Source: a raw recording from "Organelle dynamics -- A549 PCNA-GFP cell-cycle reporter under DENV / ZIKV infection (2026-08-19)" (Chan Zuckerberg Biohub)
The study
Live A549 human lung adenocarcinoma cells, endogenously tagged with PCNA-GFP, were left uninfected (well B2) or infected with dengue (B3) or Zika virus (B4) at MOI 5, seeded at 70,000 cells per well, and imaged in 3D on the mantis label-free and light-sheet microscope. The record lists 25 fields per condition.

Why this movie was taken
It is one dengue field from a collection made to follow this marker with and without infection; it was not chosen for what it shows. Left panel: fluorescence, white = PCNA-GFP, a cell-cycle reporter of DNA replication foci in S phase. Right panel: label-free phase of the same field, one plane. 67 frames, 30 min apart, 5 to 38 h after infection; virus was added before filming. 0.227 µm per pixel. Fluorescence is a projection that may not span the cells' whole depth, reduced in size, gamma 0.55, fixed contrast; the brightest parts can saturate. No correction for bleaching, drift or focus. No channel reports which cells are infected, and virtual-stain channels are not shown. Fields of one well can overlap and are not independent replicates.

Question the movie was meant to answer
During dengue infection, do the PCNA-GFP signal and the cells' appearance in phase change over time, and if so how and when?

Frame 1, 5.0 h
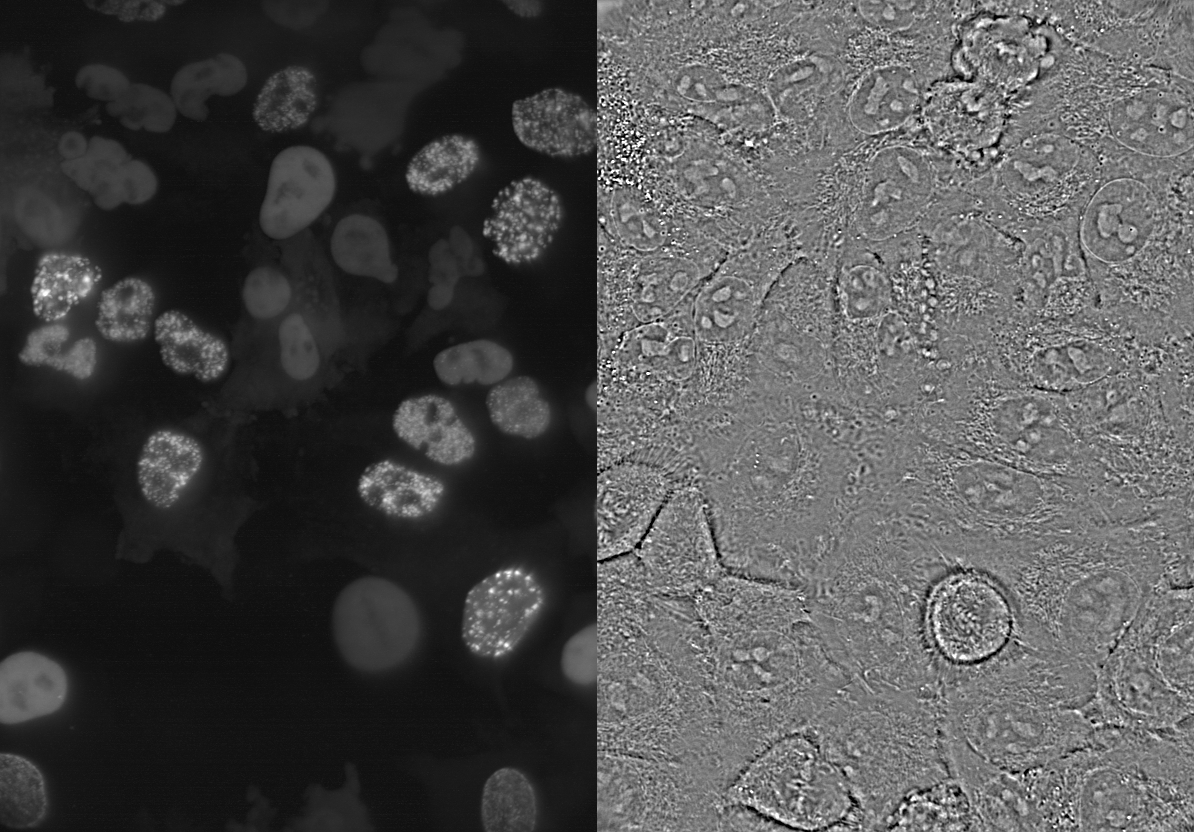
These A549 lung epithelial cells are still cycling in an attached, nearly continuous sheet. PCNA is the sliding clamp that holds DNA polymerases on the template. It is diffuse in the nucleus in G1 and G2 and gathers at replication sites in S phase, so the tagged protein reports where each cell is in its cycle. Dengue copies its RNA on remodelled ER membranes in the cytoplasm, so any effect on PCNA would be indirect, through stress, cell-cycle arrest or death.

At 5 h, roughly half of the clearly visible nuclei carry PCNA foci. Most have many fine foci, typical of early to mid S phase, while a few, at the left, in the upper right and in the lower part of the field, have coarser, brighter spots, suggesting later S. Smooth nuclei with dark nucleoli are probably in G1 or G2, which one frame cannot separate. One cell has rounded up, its PCNA spread through the cell except for a darker central band, consistent with chromosomes at metaphase excluding it.

In phase, most cells are flat, with clear nucleoli and granular cytoplasm. Two rough, blebbed cells near the top may be dying, and several nuclei are lobed. Neither can be pinned on dengue this early, and nothing here identifies infected cells.

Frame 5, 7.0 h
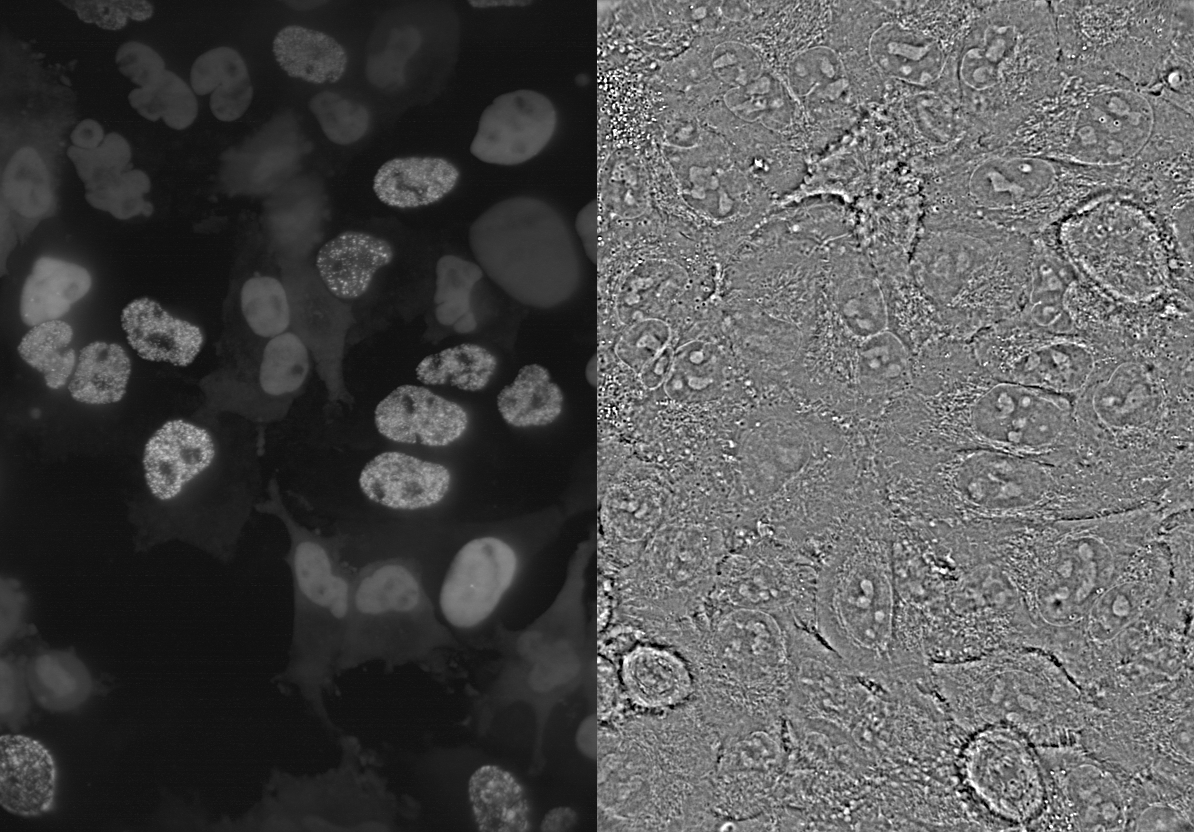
The cells are still moving quickly through the cycle, with entry into and exit from S phase and mitosis all visible in two hours. Four nuclei with coarse foci, including the late-S one below, lose them and become smooth and bright, as expected when replication ends and PCNA unloads into the G2 nucleoplasm. Two smooth nuclei gain foci, one almost at once and one building from a few spots to many, so these were probably G1 cells starting replication.

The metaphase cell split by 5.5 h, and its daughters have respread with small, dim, smooth nuclei. A smooth nucleus in the upper centre rounded up and divided, so it was in G2. Near the right edge, another cell rounded by 7 h where a nucleus had just lost its foci; if it is the same cell, its G2 was unusually short.

The two blebbed cells I suspected were dying flattened into a pair with intact nuclei, so they were probably post-mitotic daughters. I see no cell-cycle block.

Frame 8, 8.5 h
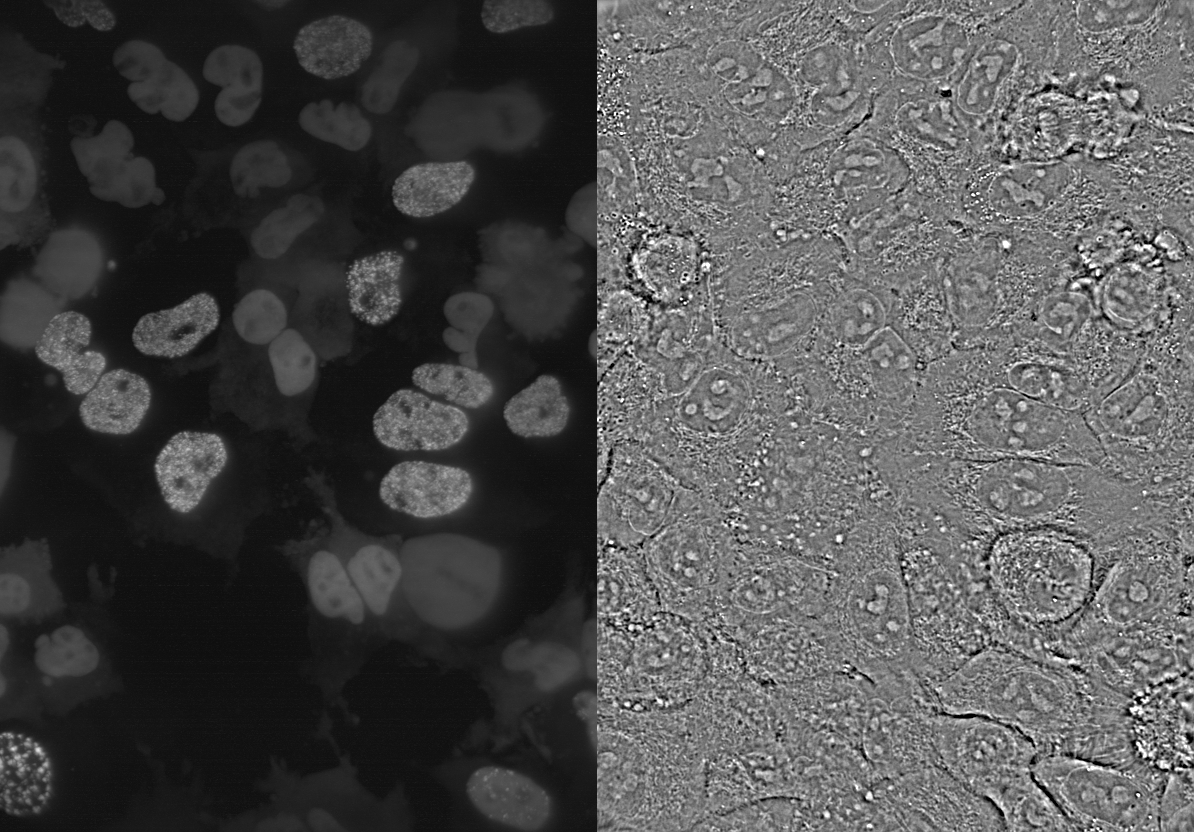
The cells are completing G2 and dividing in quick succession, so there is still no sign of a block. The three smooth, bright nuclei, one on the left, one in the upper right and one lower down, all enter mitosis, which supports reading them as G2. As each nuclear envelope breaks down, PCNA disperses through the rounded cell and dims. The left cell rounds by 8.0 h and forms two dim daughters by 8.5 h. The other two keep their nuclei until 8.0 h; the upper one is then elongated and perhaps dividing, the lower one round.

The cell already rounded near the right edge split by 7.5 h. Its daughters bleb strongly, as cells often do while respreading, so this is not evidence of death.

S phase also advances: the lower-left nucleus gathers PCNA into fewer, larger foci, typical of late S, while the lower-right nucleus loses nearly all of its foci, probably finishing replication. Most other S-phase nuclei keep fine foci.

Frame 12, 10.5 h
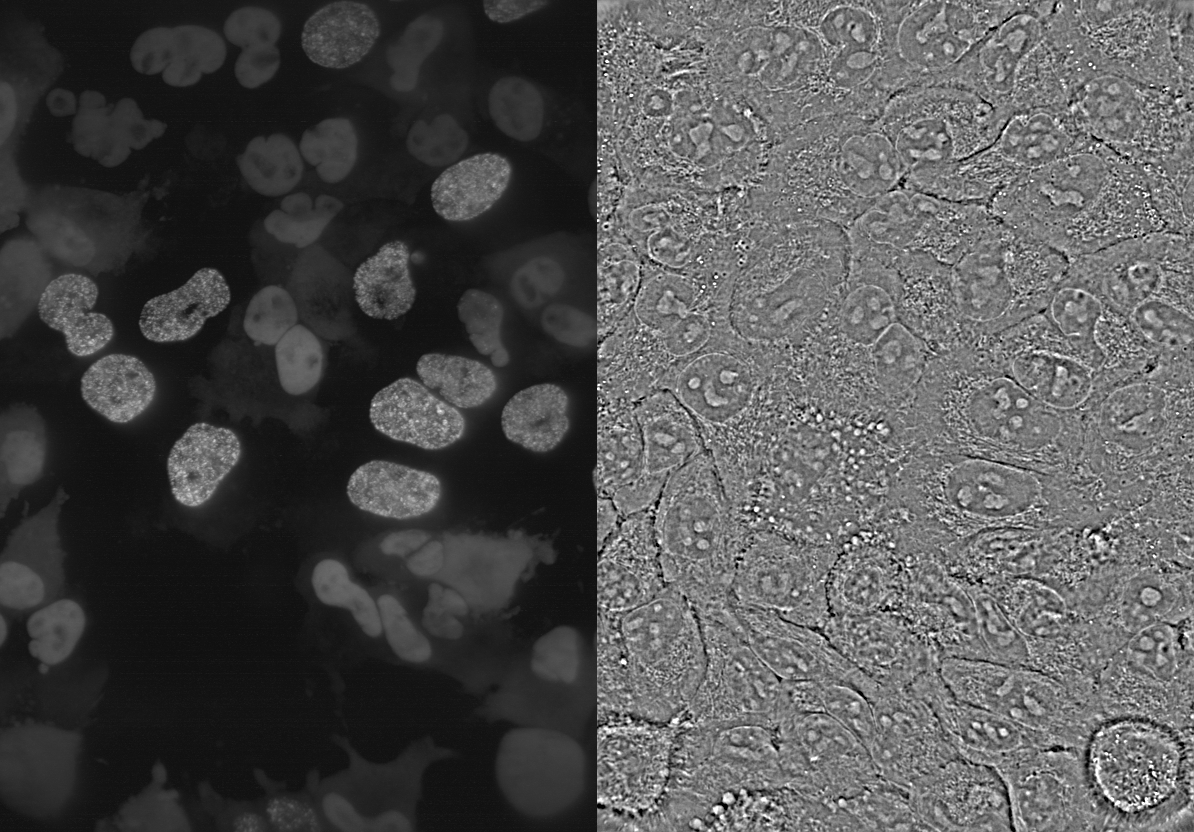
The cells keep passing from S phase through G2 into mitosis, so division still shows no block. The lower-left nucleus drops from many large foci to a few by 9.0 h, is smooth at 9.5 h, and by 10.5 h has dispersed its PCNA through a rounded cell. The lower-right nucleus loses its last foci by 9.0 h and rounds by 10.5 h too. Both spend only about 1 to 1.5 h in visible G2, so the short G2 I called unusual earlier may be normal here.

The upper-right mitotic cell divides by about 9.0 h and its daughters respread with small, dim nuclei. The lower-central one seems to divide abnormally: by 10.0 h three small, dim nuclei lie beside a spreading body that keeps its PCNA dispersed and shows no nucleus through 10.5 h, perhaps because chromosomes were shared unequally. In the dark lower centre, a cell without detectable PCNA-GFP also divides around 10.0 h, so fluorescence alone undercounts cycling cells.

Most central S-phase nuclei retain fine foci. Around one, cytoplasmic vesicles or droplets look more prominent by 10.5 h; focus could contribute, and infection cannot be inferred.

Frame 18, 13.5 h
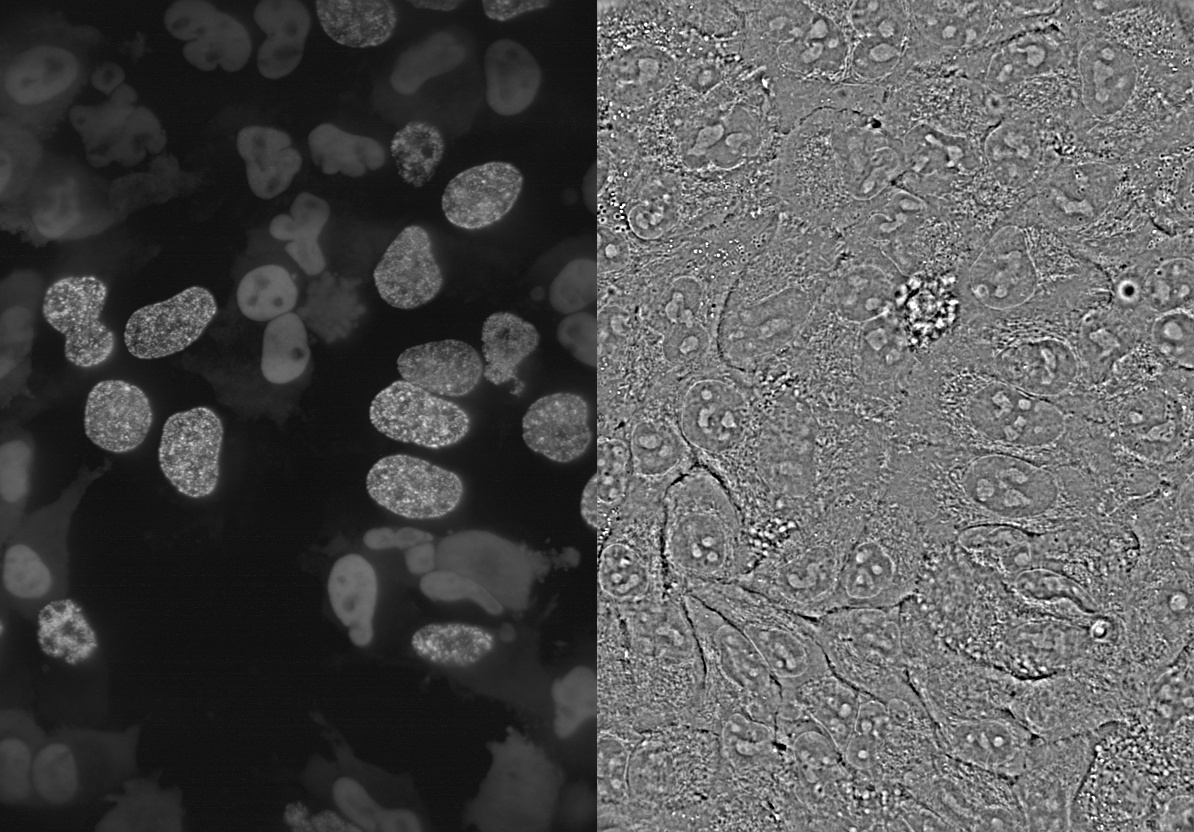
Cells are entering S phase as well as leaving it, so the G1/S transition remains open at 13.5 h. Four smooth nuclei load PCNA onto chromatin: one right of centre gains foci by 11.0 h, one at lower left and one in the upper right by 12.5 h, and one in the lower centre between about 12 and 12.5 h. They were therefore in G1. Most older S-phase nuclei in the centre keep foci throughout; replication is ongoing, but without an uninfected comparison I cannot call it slow.

Mitosis also continues: the two rounded cells at the bottom divide or respread by 11.5 h, and in phase a cell at lower right with little or no PCNA-GFP is pinched between two separated chromosome masses at 13.0 h, as in late anaphase or telophase.

By 13.5 h a central cell with dim, dispersed PCNA abruptly contracts and blebs, its outline turning spiky. This is possibly early apoptosis, though mitotic rounding is not excluded. Around the droplet-rich S-phase nucleus, droplets become fewer and cluster at its two ends, which weakens my suggestion of a progressive build-up.

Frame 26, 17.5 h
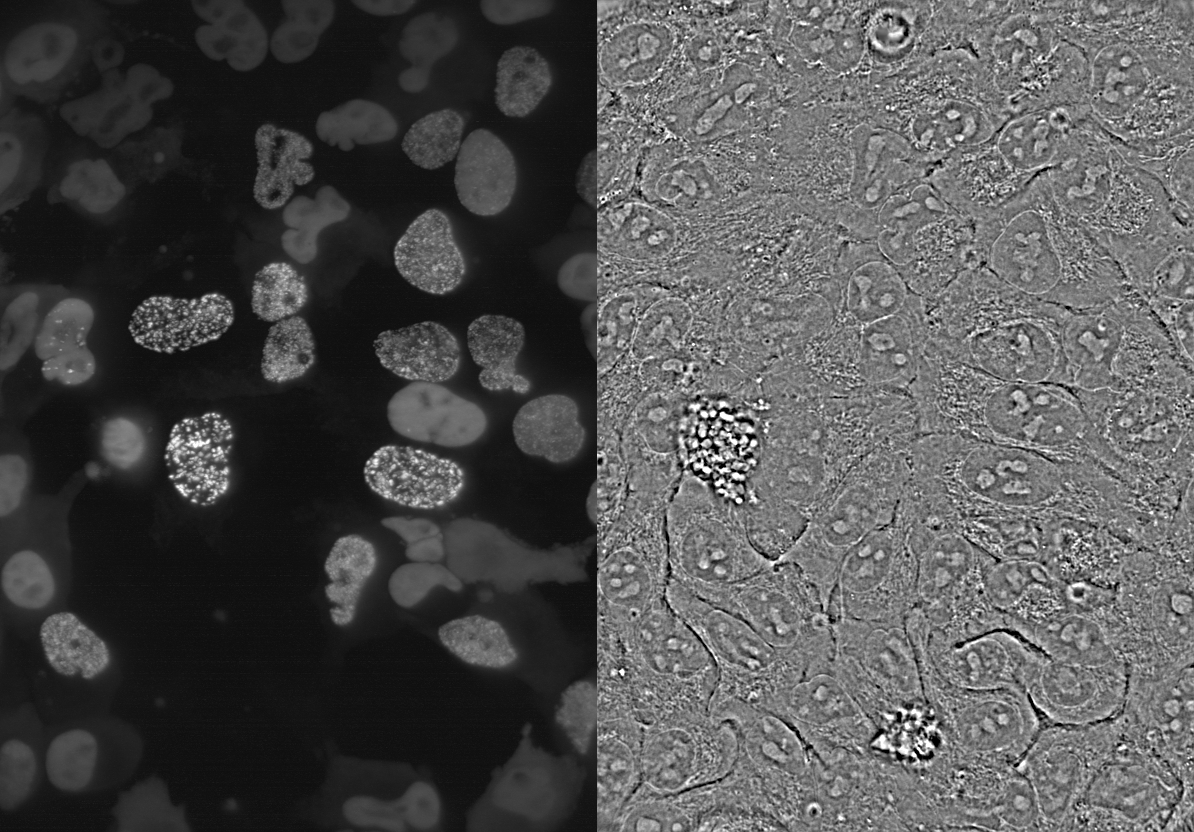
Cell death is now appearing alongside continued cycling. The central cell I suspected at 13.5 h was apoptotic: it breaks into several PCNA-containing bodies by 15.0 h, and they disperse afterward. A second cell, left of centre, still has fine foci at 16.0 h, weaker by 17.0 h, then collapses by 17.5 h into a small, blurred remnant beneath violently blebbing cytoplasm. It seems to have died without dividing, probably from S phase. A third cell, without detectable PCNA-GFP, blebs in the lower centre from 15.5 h and does not respread, so it is probably dying too. Dengue could cause this, but so could background death or imaging stress.

Surviving cells keep replicating. Paired central nuclei load PCNA together by 15.0 h, as sisters often do, while the lobed nucleus below them does so too. The middle right-hand nucleus coarsens, then turns smooth by 17.0 h; the bilobed left one nearly does by 17.5 h. I see no clear labelled mitosis, possibly because few cells were in G2.

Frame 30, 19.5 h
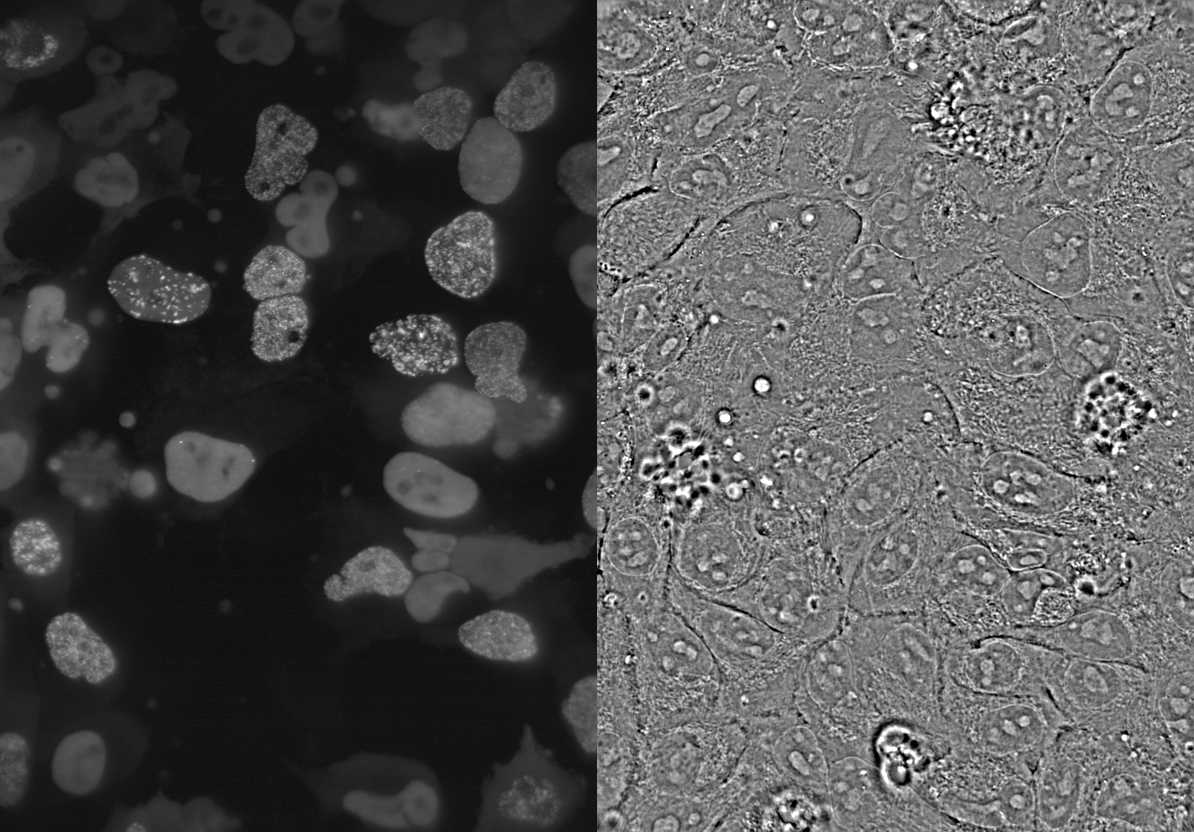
Death is spreading through the sheet while neighbouring cells still finish replication. The collapsed cell on the left breaks into PCNA-containing bodies by 18.0 h, supporting apoptosis. A right-hand cell, whose nucleus was finely textured and probably in S phase at 17.5 h, starts blebbing at 18.0 h, condenses by 18.5 h and has dispersed its PCNA by 19.5 h. An upper-right cell with a smooth nucleus begins blebbing at 19.5 h, so loss is probably not confined to S phase. Dengue is plausible, but without infection labels or a control it remains unproven.

Two central nuclei show how abruptly S phase ends: foci become fewer and larger, then PCNA fills the nucleoplasm, nearly smooth by 19.0 h. The upper-left nucleus follows at 19.5 h. The nucleus that turned smooth at 17.0 h is still undivided, a longer G2 than I saw earlier; its fading nucleoli might mean prophase or defocus.

Several formerly smooth peripheral nuclei gain foci by 19.5 h. S entry is likely, but the patchy, coarse pattern in some could be stress-related.

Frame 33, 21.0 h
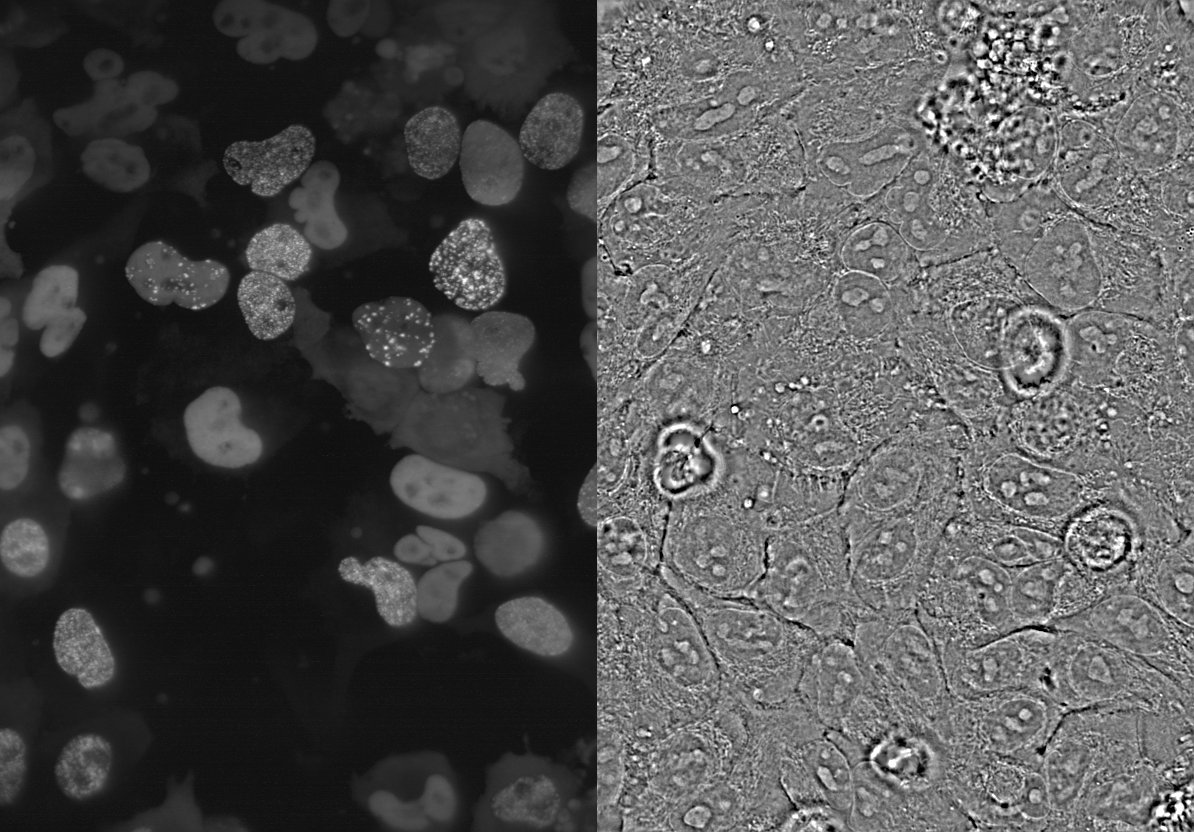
A cell that left S phase at about 17 h now completes mitosis, so the sheet is still dividing despite ongoing death. Its smooth right-of-centre nucleus disperses PCNA through the cell at 20.0 h and two dim neighbouring cells follow at 20.5 h; by 21.0 h they are spreading, probably as daughters, with faint nuclei. That supports prophase as the reason for its fading nucleoli, and gives a G2 of about 3 h, longer than most earlier ones but not arrested.

Replication also advances. The coarse nucleus above it is down to scattered large foci by 21.0 h, and the upper-right one coarsens, both typical of late S. The bean-shaped central-left nucleus still holds scattered bright foci in a PCNA-filled nucleoplasm, so its last replication lingers, while the nucleus below it that finished near 19 h has lost its remaining spots. A smooth lower-left nucleus gains foci from 20.5 h, probably entering S phase.

The upper-right cell that was blebbing has fragmented, so it was dying. Lower on the right, the spread body left without a visible nucleus by the abnormal division near 9 h, its PCNA dispersed ever since, retracts and blebs at 20.0 h and stays round. Delayed death after that failed mitosis seems likelier than a new mitosis, but its fate is unresolved.

